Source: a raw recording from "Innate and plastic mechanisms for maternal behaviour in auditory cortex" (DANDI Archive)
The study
Mouse pups away from the nest emit ultrasonic distress calls, and virgin females can learn to retrieve them while co-housed with a mother and litter. The authors imaged excitatory or inhibitory neurons in female auditory cortex during tones, recorded pup calls and calls morphed in speed, asking how much call sensitivity is innate and how experience and oxytocin shape it.

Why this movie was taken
It is one of many recordings made at stages before and after retrieval begins. This C57BL/6 virgin, tested for retrieval every 12 hours, had begun to retrieve. Prototypical calls (with the most common interval between syllables) were played; the session name lists 71b, j6a and 61f. Sound times are not stored. One grey panel shows in vivo two-photon calcium imaging of excitatory neurons; a cell brightens as calcium rises with firing. The indicator's name and the scale are not recorded. The clip is 232 frames, about 0.26 s apart (59.14 s), from raw frames 125-358 of 1220. It has a 3-frame running mean (0.8 s), slight smoothing, fixed contrast with gamma 0.7 and 1.5-fold enlargement. Motion and bleaching are uncorrected, so shifts of the image can mimic brightness changes; brief events are blurred. The clip was not chosen for its content and may be uneventful.

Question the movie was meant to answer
Do excitatory neurons in the auditory cortex of a retrieving virgin change their calcium signal while prototypical pup calls are played, and which ones?

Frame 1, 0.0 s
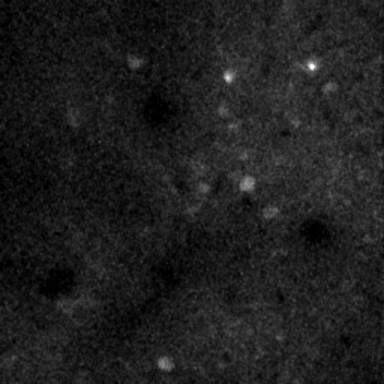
Excitatory neurons of the auditory cortex receive sound-driven input from the thalamus and from one another, while local inhibitory cells, unlabelled here, restrain when and how strongly they fire. Spikes open voltage-gated calcium channels, and the indicator turns that calcium into light that, in cortex generally, outlasts the spikes by a second or so. Cortical responses to sound are typically sparse, so a call should recruit only a subset of cells. The experiment asks which cells respond to prototypical pup calls in a virgin that now retrieves; in other work, maternal experience and oxytocin shift the excitation-inhibition balance toward reliable call responses.

At this moment the population looks mostly quiet: a few somata stand out from dim neuropil, the mesh of axons and dendrites, and many other neurons are probably present but too low in calcium to see. Two compact, very bright cells could be firing, or could be filled with indicator or chronically high in calcium; one frame cannot separate these. A rounder, moderately bright soma and a similar distant one probably show resting fluorescence, and fainter neighbours look ring-like, as when the nucleus excludes indicator. Dark gaps are probably blood vessels. Without sound times, only later rises and decays can reveal activity.

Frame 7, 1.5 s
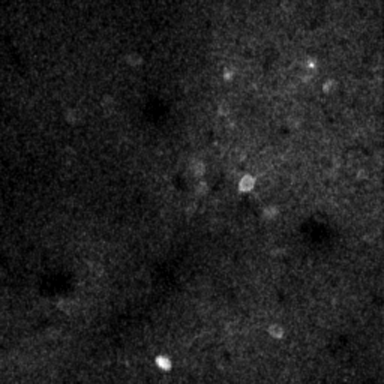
A few excitatory neurons probably raise their calcium in the last half second, while most of the population stays dim. The distant lower neuron, the round soma far from the main group, begins to brighten around 1.0 s and is much brighter by 1.5 s. A ring-shaped soma well away from it, barely detectable before, appears at the same time, and the rounder central soma brightens last, at 1.5 s. A burst of spikes would load calcium this quickly, and the near-coincidence would fit shared input, perhaps a call.

A shift in depth could also contribute: the image moves slightly, the central soma changes from a filled disc to a sharper ring, as if sliced through its nucleus, and the two compact bright cells fade together. Their fading could instead be calcium clearance. The large gain in the distant lower neuron is the best candidate for firing; its earlier brightness, which I read as resting, may be only its baseline. Decay in place would support activity.

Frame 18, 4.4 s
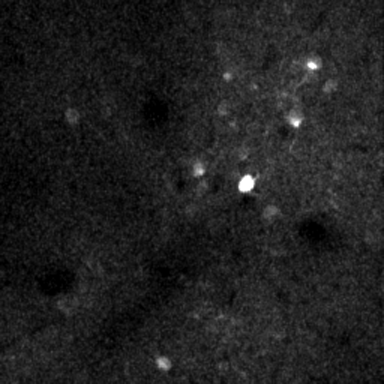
Individual excitatory neurons load calcium in succession rather than together. The central soma goes from a ring to display saturation by 2.0 s, and its dendrite lights up with it, which fits a strong spike burst with action potentials spreading back into the dendrite. A depth shift alone is now an unlikely explanation. The dendrite fades by 3.8 s while the soma stays saturated; thin processes generally clear calcium faster because of their high surface-to-volume ratio, and saturation may hide somatic decay.

A nearby neuron also brightens by 2.0 s and stays raised. One compact bright cell recovers from about 3.1 s, so it is not simply a static, indicator-filled cell. Another soma below it, with thin processes, brightens abruptly only at 4.4 s. Meanwhile the distant lower neuron, after peaking near 1.8 s, dims in place, and the ring-shaped soma that rose with it fades, supporting earlier transients. This staggering could reflect different call responses or spontaneous firing; without sound times, neither can be assigned.

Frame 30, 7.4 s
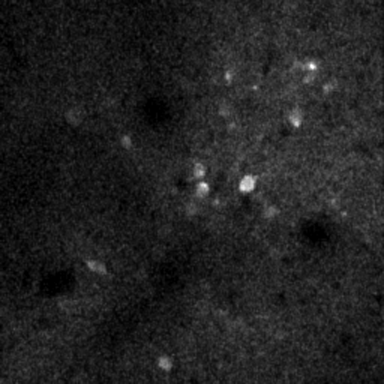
The active set turns over: neurons that fired earlier clear their calcium while a different few load it. The central soma stays saturated to 4.9 s, then dims steadily to 6.9 s, exposing the decay that saturation had hidden. So slow a fall probably reflects a large calcium load leaving through pumps and exchangers, plus slow indicator unbinding, though tapering spikes could prolong it. The neuron that brightened at 4.4 s peaks near 4.6 s and loses about half its gain within a second, as its thin processes vanish; its soma then holds a lower plateau from about 6 s, so it may still spike at a low rate.

From about 6.4 s, an elongated cell beside a blood vessel and a small distant soma emerge from near invisibility. A soma in the central pair, faint until then, climbs to its brightest at 7.4 s, as its dimmed partner partly recovers. The field moves slightly at 7.4 s, but the rises begin earlier, so firing is likelier than movement. Their near-coincidence could reflect a call or shared spontaneous activity; most excitatory neurons remain dim.

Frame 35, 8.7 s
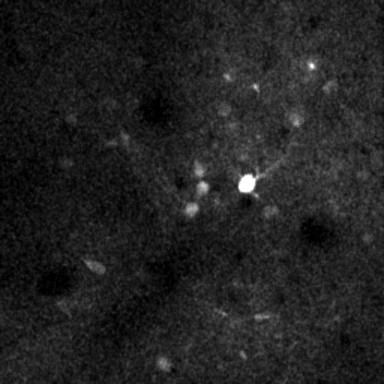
The central excitatory neuron fires strongly again, loading calcium before its earlier transient has fully cleared. Its soma holds a partly decayed level to 7.9 s, climbs at 8.2 s and saturates by 8.4-8.7 s, while the long dendrite it lit at 2.0 s reappears with short processes around the cell body. The same soma-dendrite pattern fits another burst with spikes spreading back into the dendrites. Two bursts about 6 s apart could follow repeated calls or this cell's own spontaneous firing.

A soma just below the central pair starts slightly earlier, around 7.9 s, and stays raised, while both members of the pair hold the level they reached near 7.4 s. The elongated cell beside the vessel remains visible, so its signal is not a brief flash.

Thin segments light up elsewhere by 8.4-8.7 s without visible cell bodies, probably dendrites of neurons outside the plane. A small depth shift could reveal them too, but would not readily explain the central cell's large gain.

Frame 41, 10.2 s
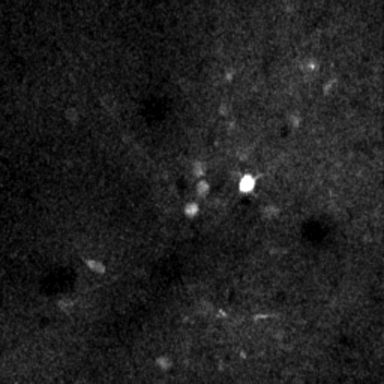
The central excitatory neuron is probably leaving its second burst: calcium clears from its dendrite while its soma stays loaded. The dendrite is clearest around 9.0 s, then fades until only a short stub beside the cell body remains at 10.2 s. This repeats the first transient, fitting faster clearance in thin processes, although the distal part was dimmer and would drop from view first in any case. The saturated soma cannot show whether spiking has stopped.

Its neighbours follow their own time courses. The soma below the central pair brightens a little further to about 9.5 s and stays raised, and the elongated cell beside the vessel holds its signal, so either may be firing at a low rate or clearing calcium slowly. Several cells farther away dim, and a small bright process among them nearly disappears by 10.0 s. A slight depth shift could contribute to that shared dimming. No large new somatic rise appears, so nothing here marks a fresh call response.

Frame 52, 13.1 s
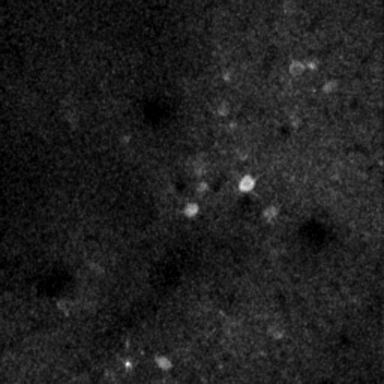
The central excitatory neuron comes down from its second burst, while calcium rises in a different small set of cells. Its soma stays saturated to about 11.3 s, then dims to a ring by 13.1 s as the indicator-poor nucleus shows through. Saturation lasted about 3 s after both bursts, which suggests calcium loads of similar size, though the display limit hides the true peaks. The elongated cell beside the vessel also fades steadily to near invisibility, so its signal was probably a slow transient. The soma below the central pair falls much less, so it may still be spiking.

A small bright spot with a thin process appears near the distant lower soma by 11.8 s, probably a dendrite of an out-of-plane neuron. That soma brightens by 12.5 s, and a ring-shaped cell beside a compact bright one emerges only at 13.1 s. These staggered gains fit separate firing better than one shared call response, but a small depth shift could contribute.

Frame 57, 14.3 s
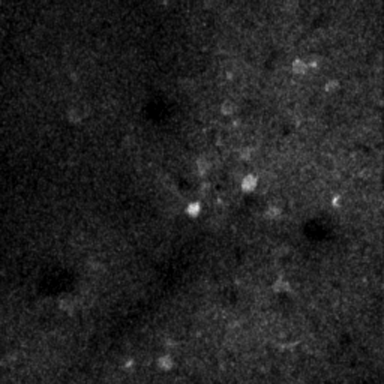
The plane of tissue being sampled probably shifts here, so only part of this interval can be read as firing. The central excitatory neuron dims further, but its ring becomes a more filled disc by 13.8 s. The ring-shaped cell beside the compact bright one fills in too, and the field slides slightly. A cut moving off the nuclei would do this, so the central cell's ring at 13.1 s may have depended on depth as well as falling calcium. Its continued dimming still fits clearance.

A compact crescent near a vessel appears at 13.8 s and becomes very bright by 14.3 s, possibly the edge of a soma or a dendrite that is loading calcium. A triangular, pyramidal-looking soma and a separate thin process emerge at 14.1-14.3 s. These could be newly active neurons or structures entering the plane. The soma below the central pair stays bright while the central cell fades, which fits continued spiking but does not prove it.

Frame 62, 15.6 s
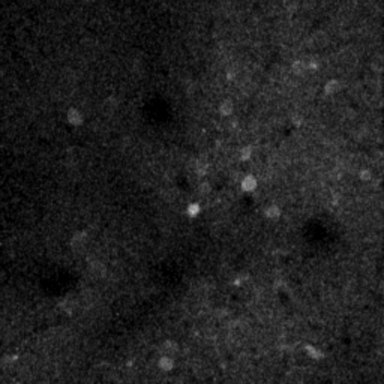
The tissue plane probably shifts again from about 15.1 s, so the changing set of visible cells cannot be read purely as firing. Several somata become rounder, some with faint rings, while the triangular soma and thin process that appeared at about 14.3 s fade; a cut returning toward cell centres would do both. The crescent beside the vessel begins fading by 14.6-14.8 s, before this change, so a brief calcium transient in a small compartment remains possible.

The best new candidate for firing is an elongated structure near the thin process, perhaps a tangentially cut soma or thick dendrite: it appears at 14.6 s and stays bright through the shift, dimming slightly by 15.6 s.

A different isolated soma, alone on the far side of a large vessel from the main group, shows its first clear rise at 15.4-15.6 s. It has been faint until now, and its gain coincides with the rounder, ring-like outlines elsewhere, so depth may contribute. The central neuron stays moderately bright, without a third burst, and the soma below the central pair finally dims.

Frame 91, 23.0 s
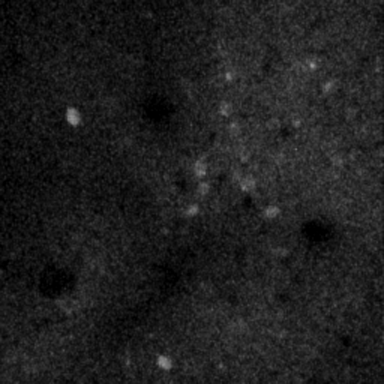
The distant lower neuron fires the clearest burst of this interval, about 16 s after the one near 1.5 s. Its soma is dim at 16.9 s, near saturation by 18.2 s, then fades progressively to 23.0 s: fast loading and slow clearance, as expected of a somatic calcium transient. The spot and thin process beside it light up together with the soma and reach their baseline sooner. They also preceded its brightening near 12 s, so they may belong to this neuron's dendrite rather than to the out-of-plane cell I suggested. No population-wide rise accompanies the burst, which argues against a depth shift; whether a call drove it is unknown.

Other neurons follow their own timing. A faint soma neighbouring the isolated one appears near 16.5-17 s while the isolated soma holds its gain. The upper cell of the central pair brightens by 19.5 s, and the isolated soma rises again between 20.5 and 21.8 s and stays bright as many others dim, strengthening the case that it fires. The central neuron declines without a third burst. The elongated structure fades by 18.2 s, fitting clearance, though cell outlines still change enough that depth may contribute.

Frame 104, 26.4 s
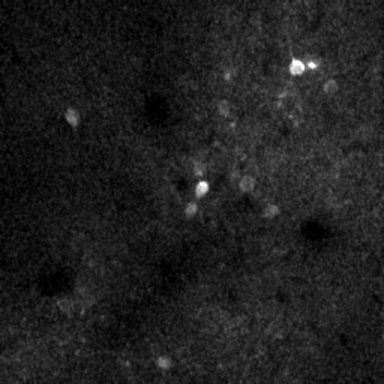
Two excitatory neurons load calcium almost together, probably by firing bursts, while most of their neighbours stay near their previous levels. A soma beside the small compact bright cell is undetectable at 25.3 s, then a bright ring with a thin process by 25.9 s, and brighter still at 26.4 s. Its dimmer centre fits a nucleus that excludes indicator, and the process is probably a dendrite invaded by back-propagating spikes. The compact cell flares slightly later, so it could be a separate neuron or a process of this one.

The lower cell of the central pair climbs from about 25.3 s to near saturation, while its partner and the central neuron stay dim. Some outlines become rounder, so depth may shift slightly, but that would not explain such selective gains. Shared input, perhaps a call, could recruit both cells; chance overlap of spontaneous bursts remains possible. Faint segments appearing nearby at 26.4 s may be dendrites. The isolated soma dims by 24.6 s, fitting clearance after its earlier rise.

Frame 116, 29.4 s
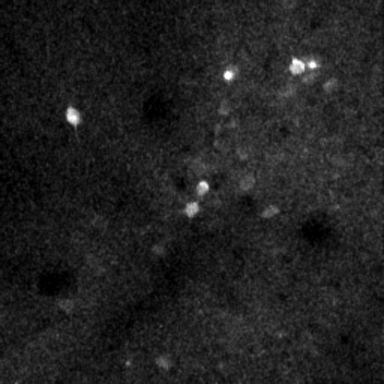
Several excitatory neurons fire within about a second, the closest grouping so far. The isolated soma, dim at 27.9 s, rises by 28.4 s and nears saturation by 28.9 s. A thin process extends from its base at 28.9 s and is already fading at 29.4 s while the soma stays bright. This soma-dendrite pattern makes firing far likelier than the depth shift I had allowed for. The ring-shaped soma beside the first compact cell, which had dimmed by 27.9 s, recovers by 28.4-28.9 s, probably from a second burst. The second compact cell, bright when the recording began and mostly dim since, and the soma just below the central pair follow, most strongly at 29.4 s.

Staggered onsets could reflect one multi-syllable call recruiting cells with different latencies, or overlapping spontaneous bursts. The lower cell of the pair instead clears calcium from about 27.4 s. The first compact cell stayed saturated at its core while its ring-shaped neighbour dimmed, favouring a separate neuron without ruling out a process.

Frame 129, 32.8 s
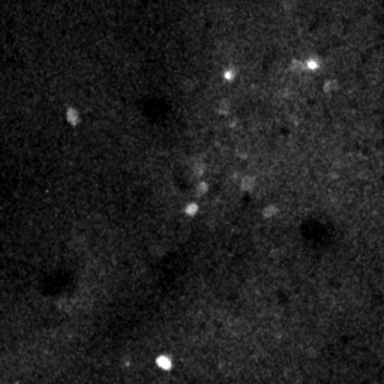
The distant lower neuron fires its third strong burst as the grouped activity near 29 s winds down. Its soma stays dim until about 31.2 s, is bright by 31.7 s and saturated by 32.3-32.8 s, roughly 14 s after its burst near 18 s. The spot and thin process beside it brighten at 30.0 s, before the soma rises, and stay dim during its burst, so they more likely belong to another neuron, as I first suggested, than to its dendrite.

The soma below the central pair peaks around 30.0 s and clears slowly, while the lower cell of the pair and the isolated soma decay steadily. The isolated soma's process disappears first. The first compact cell gains signal from 31.7 s as its ring-shaped neighbour fades, strengthening the case for two neurons. The central neuron becomes slightly more ring-like around 31.7 s, so depth may shift a little, but these opposite changes fit independent firing. A call could have driven the late burst; so could spontaneous activity.

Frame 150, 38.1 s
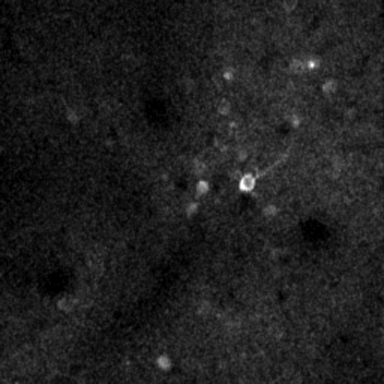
The central excitatory neuron fires a third strong burst, roughly 30 s after its second, so its bursts are irregularly spaced. It is a dim disc at 37.4 s, yet by 38.1 s its cytoplasm is bright around an indicator-poor nucleus and its long dendrite is lit again. Somatic spikes spreading back into the dendrite remain the best explanation; a depth shift would not brighten this one cell so steeply. A neighbour in the central pair begins rising by 37.4 s, slightly earlier, so shared input, perhaps a call, is possible.

Before this, the distant lower neuron and isolated soma clear calcium over about 5 s, as expected after their bursts. The neuron that burst at 4.4 s flares again, more weakly, at 33.8-34.1 s and fades gradually, brightest at its pointed end. The spot beside the lower neuron also flares then, as that soma begins to fall, further favouring a separate neuron. Near 35.6-36.1 s the first compact cell, its ring-shaped neighbour and the soma below the central pair rise slightly together while the isolated soma keeps fading, so a weak shared event is likelier than movement.

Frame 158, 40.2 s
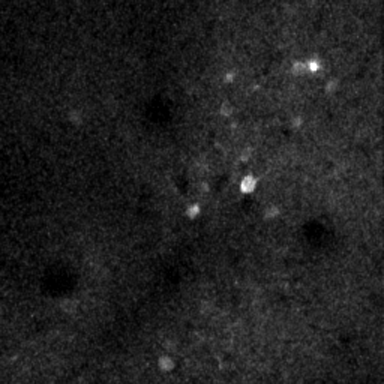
The central excitatory neuron finishes loading calcium from its third burst and begins to clear it, dendrite first. The dendrite is clearest at 38.4 s and shrinks to a short stub by 39.9 s, while the soma fills to near saturation at 38.9 s and shows its mottled interior again by 39.9-40.2 s. Near-saturation lasts only about a second, against roughly three after the earlier bursts, so this calcium load was probably smaller, though a slight depth shift could contribute.

Its neighbours change in opposite directions. The pair member that rose first, by 37.4 s, fades to near its neuropil background within about 2 s, suggesting a brief burst, while the soma just below it brightens from about 39.2 s. One call might recruit them in sequence, but spontaneous firing fits as well. The compact bright cell dips around 38.9-39.2 s and flares by 39.9-40.2 s, probably from renewed firing. Most other excitatory neurons stay dim.

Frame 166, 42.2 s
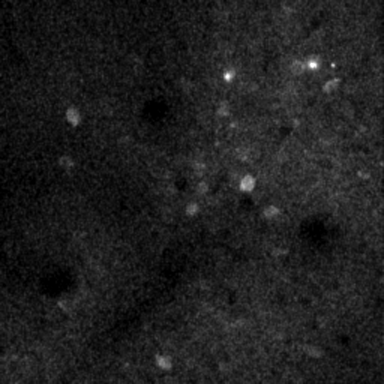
The isolated neuron probably fires again while the central neuron keeps clearing calcium from its third burst. The isolated soma is barely above neuropil at 40.2-40.5 s, is visible by 41.0 s and brightens through 42.0 s. A fainter ring-shaped neighbour with a thin process follows from about 41.0-41.5 s; a faint soma appeared in the same place near 16.5-17 s, also just after the isolated soma rose. These two cells may share input, or both may lie at a depth that tissue movement brings into view, since the field slides on both occasions. The elongated structure first seen at 14.6 s also reappears at 40.5-41.0 s, which fits that second possibility.

The second compact cell flares abruptly between 41.5 and 42.0 s, a steep, local gain that favours firing. A tiny spot that appears beside the other compact cell at the same time is probably a cross-cut process. Meanwhile the soma below the central pair dims, so its recent rise was brief.

Some outlines change too, with one soma becoming a crescent and faint segments coming and going. Staggered onsets about a second apart could follow one call or separate spontaneous bursts.

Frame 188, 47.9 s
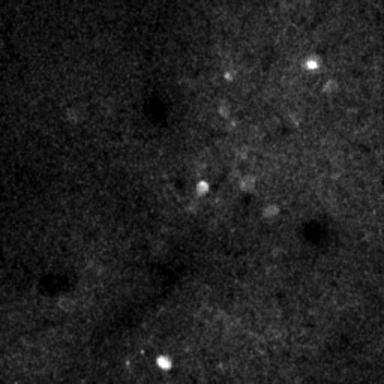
The distant lower neuron fires its fourth strong burst, about 11 s after its third. Its soma goes from moderate to display saturation between 42.2 and 43.3 s and is still very bright at 47.9 s. It stays up longer than after any earlier burst, so it probably loaded more calcium or kept spiking. The spot beside it now brightens with the soma and fades first, so whether it is this cell's dendrite is again open.

Elsewhere, calcium clears for about 4 s: the central neuron, the isolated soma and its ring-shaped neighbour, the soma below the central pair and the second compact cell all dim. The elongated cell beside the vessel then brightens briefly near 46.1-47.1 s. Between 46.9 and 47.9 s the lower soma of the central pair becomes bright while the first compact cell flares. The central neuron and the soma below and beside it barely change then, so firing is likelier than a depth shift. These two cells also rose close together near 26 s, which hints at shared input, perhaps a call, but two coincidences could be chance.

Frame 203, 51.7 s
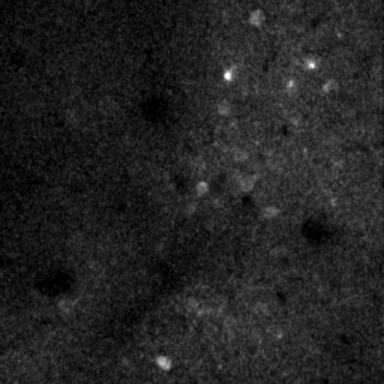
Calcium clears from the last bursts for about 3 s, then a new small group of excitatory neurons probably fires almost together. The bright member of the central pair holds until 48.6 s and then fades steadily, while the distant lower neuron leaves saturation at about 48 s and dims through the interval. Its plateau of nearly 5 s again suggests a larger calcium load or continued spiking. The first compact cell also declines, so its flare was a transient.

The second compact cell begins rising by 51.2 s and is very bright at 51.7 s. A small soma between the two compact cells and a ring-like soma at the far edge of the field emerge at 51.5-51.7 s. Neither was visibly active before, and the edge cell is separate from the isolated neuron, which stays dim. Shared input, perhaps a call, could recruit all three. Faint texture near the lower vessel also appears and the central neuron's outline changes, so a slight depth shift may contribute, especially to the two newly visible somata. Decay in place would favour firing.

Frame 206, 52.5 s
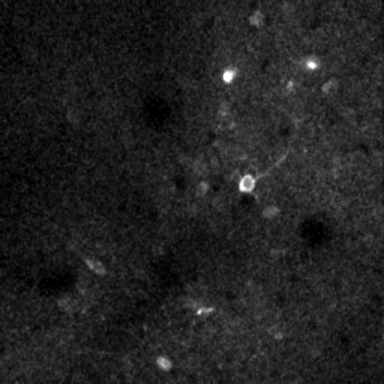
The central excitatory neuron fires a fourth strong burst, about 14 s after its third, and the wave of activity that began near 51 s widens. Its soma is still dim at 52.0 s, a clear ring at 52.2 s and near saturation at 52.5 s, when its long dendrite lights up again, as expected if spikes spread back from the soma. Its outline also sharpens, so a slight depth shift may contribute, but not the whole gain.

The elongated cell beside the vessel emerges with it at 52.2 s; it also rose about 2 s before this neuron's second burst, but it brightened near 46.6 s without any central burst, so shared input between the two is only a weak possibility. A short process in the lower field brightens from 52.0 s, suggesting that the faint texture I linked to depth was partly a dendrite loading calcium. Both compact cells brighten further, while the small soma between them and the visible central-pair member dim. Such selective recruitment could follow a call, but spontaneous firing remains possible.

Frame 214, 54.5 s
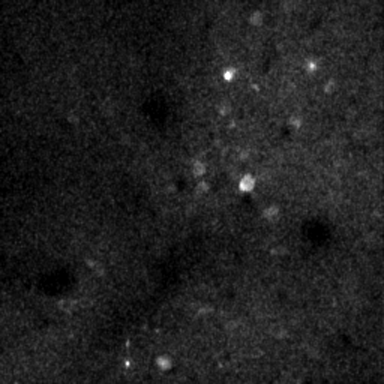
The central excitatory neuron finishes its fourth burst and clears calcium, again dendrite first. Its long dendrite and short processes are clearest at 52.7 s, much fainter by 53.3 s and gone by 53.5 s, while the soma fills from a ring to a near-saturated disc before dimming to 54.5 s. Its filled centre probably includes a slight depth shift, since other outlines also become rounder.

The wave that began near 51 s subsides with it: the elongated cell beside the vessel fades from about 53 s, and one compact cell dims while the other stays saturated longer. The short process in the lower field loses its sharp, bright core, fitting dendritic clearance or a shifting plane.

The spot and process beside the distant lower neuron flare by 54.3-54.5 s while that soma does not brighten, again favouring a separate neuron. A soma in the central pair and another nearer the compact cells emerge faintly, too weakly to distinguish firing from depth.

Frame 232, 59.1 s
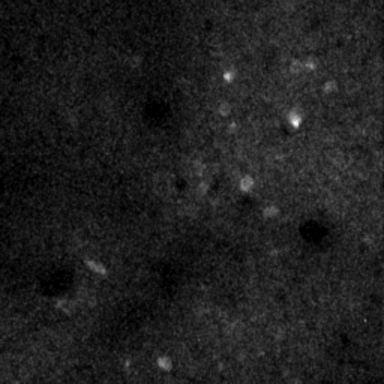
The neuron that burst at 4.4 s and flared weakly at 33.8 s fires strongly again, probably in two bursts. It is bright by 55.3 s, dips slightly at 56.1 s and peaks near saturation at 56.8-57.6 s. A thin dendrite standing straight off it is clearest at 56.8 s and nearly gone by 58.4 s, while the soma clears more slowly. This repeats the soma-dendrite pattern, so the faint signal I left open at 54.5 s was probably the start of firing, not depth.

The central neuron fades to a dim ring without a new burst, and both compact cells and the spot beside the distant lower neuron also decline. The elongated cell beside the vessel brightens, mostly at 58.1-58.4 s, while the central neuron falls, further weakening my suggestion that they share input.

Across the clip, a sparse set of excitatory neurons fires repeatedly in changing combinations. Without sound times, none can be called pup-call responsive.

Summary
Excitatory neurons in auditory cortex integrate thalamic and local input under inhibitory restraint. Spikes admit calcium, which the indicator reports with a slow decay. Here a sparse set fires in changing combinations while most of the tissue stays dim. The central neuron bursts near 2, 8, 38 and 52 s. Each time its long dendrite lights up with the soma and falls back within 1-2 s, while the soma later decays with a time constant of about 3 s, fitting spikes that spread back into a thin process; dendrites also showed faster kinetics than somata in visual cortex [PMC6974354]. The distant lower neuron bursts near 1.5, 18, 32 and 43 s, the last with the longest plateau. A pointed soma near the compact cells fires near 4.5, 34 and 55-57 s. A soma beside a compact bright cell and the lower cell of the central pair rise together near 26 s. Several cells, including the isolated soma, fire within about a second near 29 s, and a looser wave runs from 51 to 53 s. Small tissue shifts, notably near 14-17 and 39-42 s, leave some weaker changes uncertain.

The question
The movie answers this partly. Excitatory neurons clearly change their calcium signal during the session: the central neuron is saturated at 10.2 s and dim at 26.4 s, when the lower pair cell and the soma beside the compact cell are bright instead. The isolated soma, the distant lower neuron and the pointed soma also give convincing transients. Whether calls cause them cannot be answered, because sound times are missing and the bursts follow no obvious shared rhythm. The groupings near 26, 29 and 51-53 s are candidates for shared drive, but across the clip onsets cluster no more tightly than expected if each neuron fired independently. In other co-housed virgins, auditory cortex responses to pup calls grew up to the onset of retrieval [PMC8387235]; one clip cannot show such an effect.

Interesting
1. The lower pair cell and the first compact cell rise close together near 26 and 47 s. They may share input or belong to an ensemble. Confidence is low: the pair cell also rises near 7 and 38 s without the compact cell, which flares alone at other times, so two coincidences could be chance. Correlations across the full recording, against time-shuffled traces and in silence, would test this.

2. Burst size seems to vary within a neuron: the central soma stays saturated about 3 s after its first two bursts but only about 1 s or less after the next two, and the distant lower neuron's fourth plateau, nearly 5 s, is its longest. Spike number or duration may vary. Confidence is moderate, as saturation and depth interfere. Unclipped, motion-corrected traces or simultaneous cell-attached recording would help.

3. The two compact bright signals, about half the width of most active somata, flare and fade repeatedly. In another recording of this field from the same mouse, the second one looks broader and more soma-like, so it is probably a soma cut near its edge. The first stays small there too, and could be a cell edge or a cross-cut apical dendrite. I am confident that they change, but less so of their identity. A depth stack with fast multi-plane imaging would trace them.

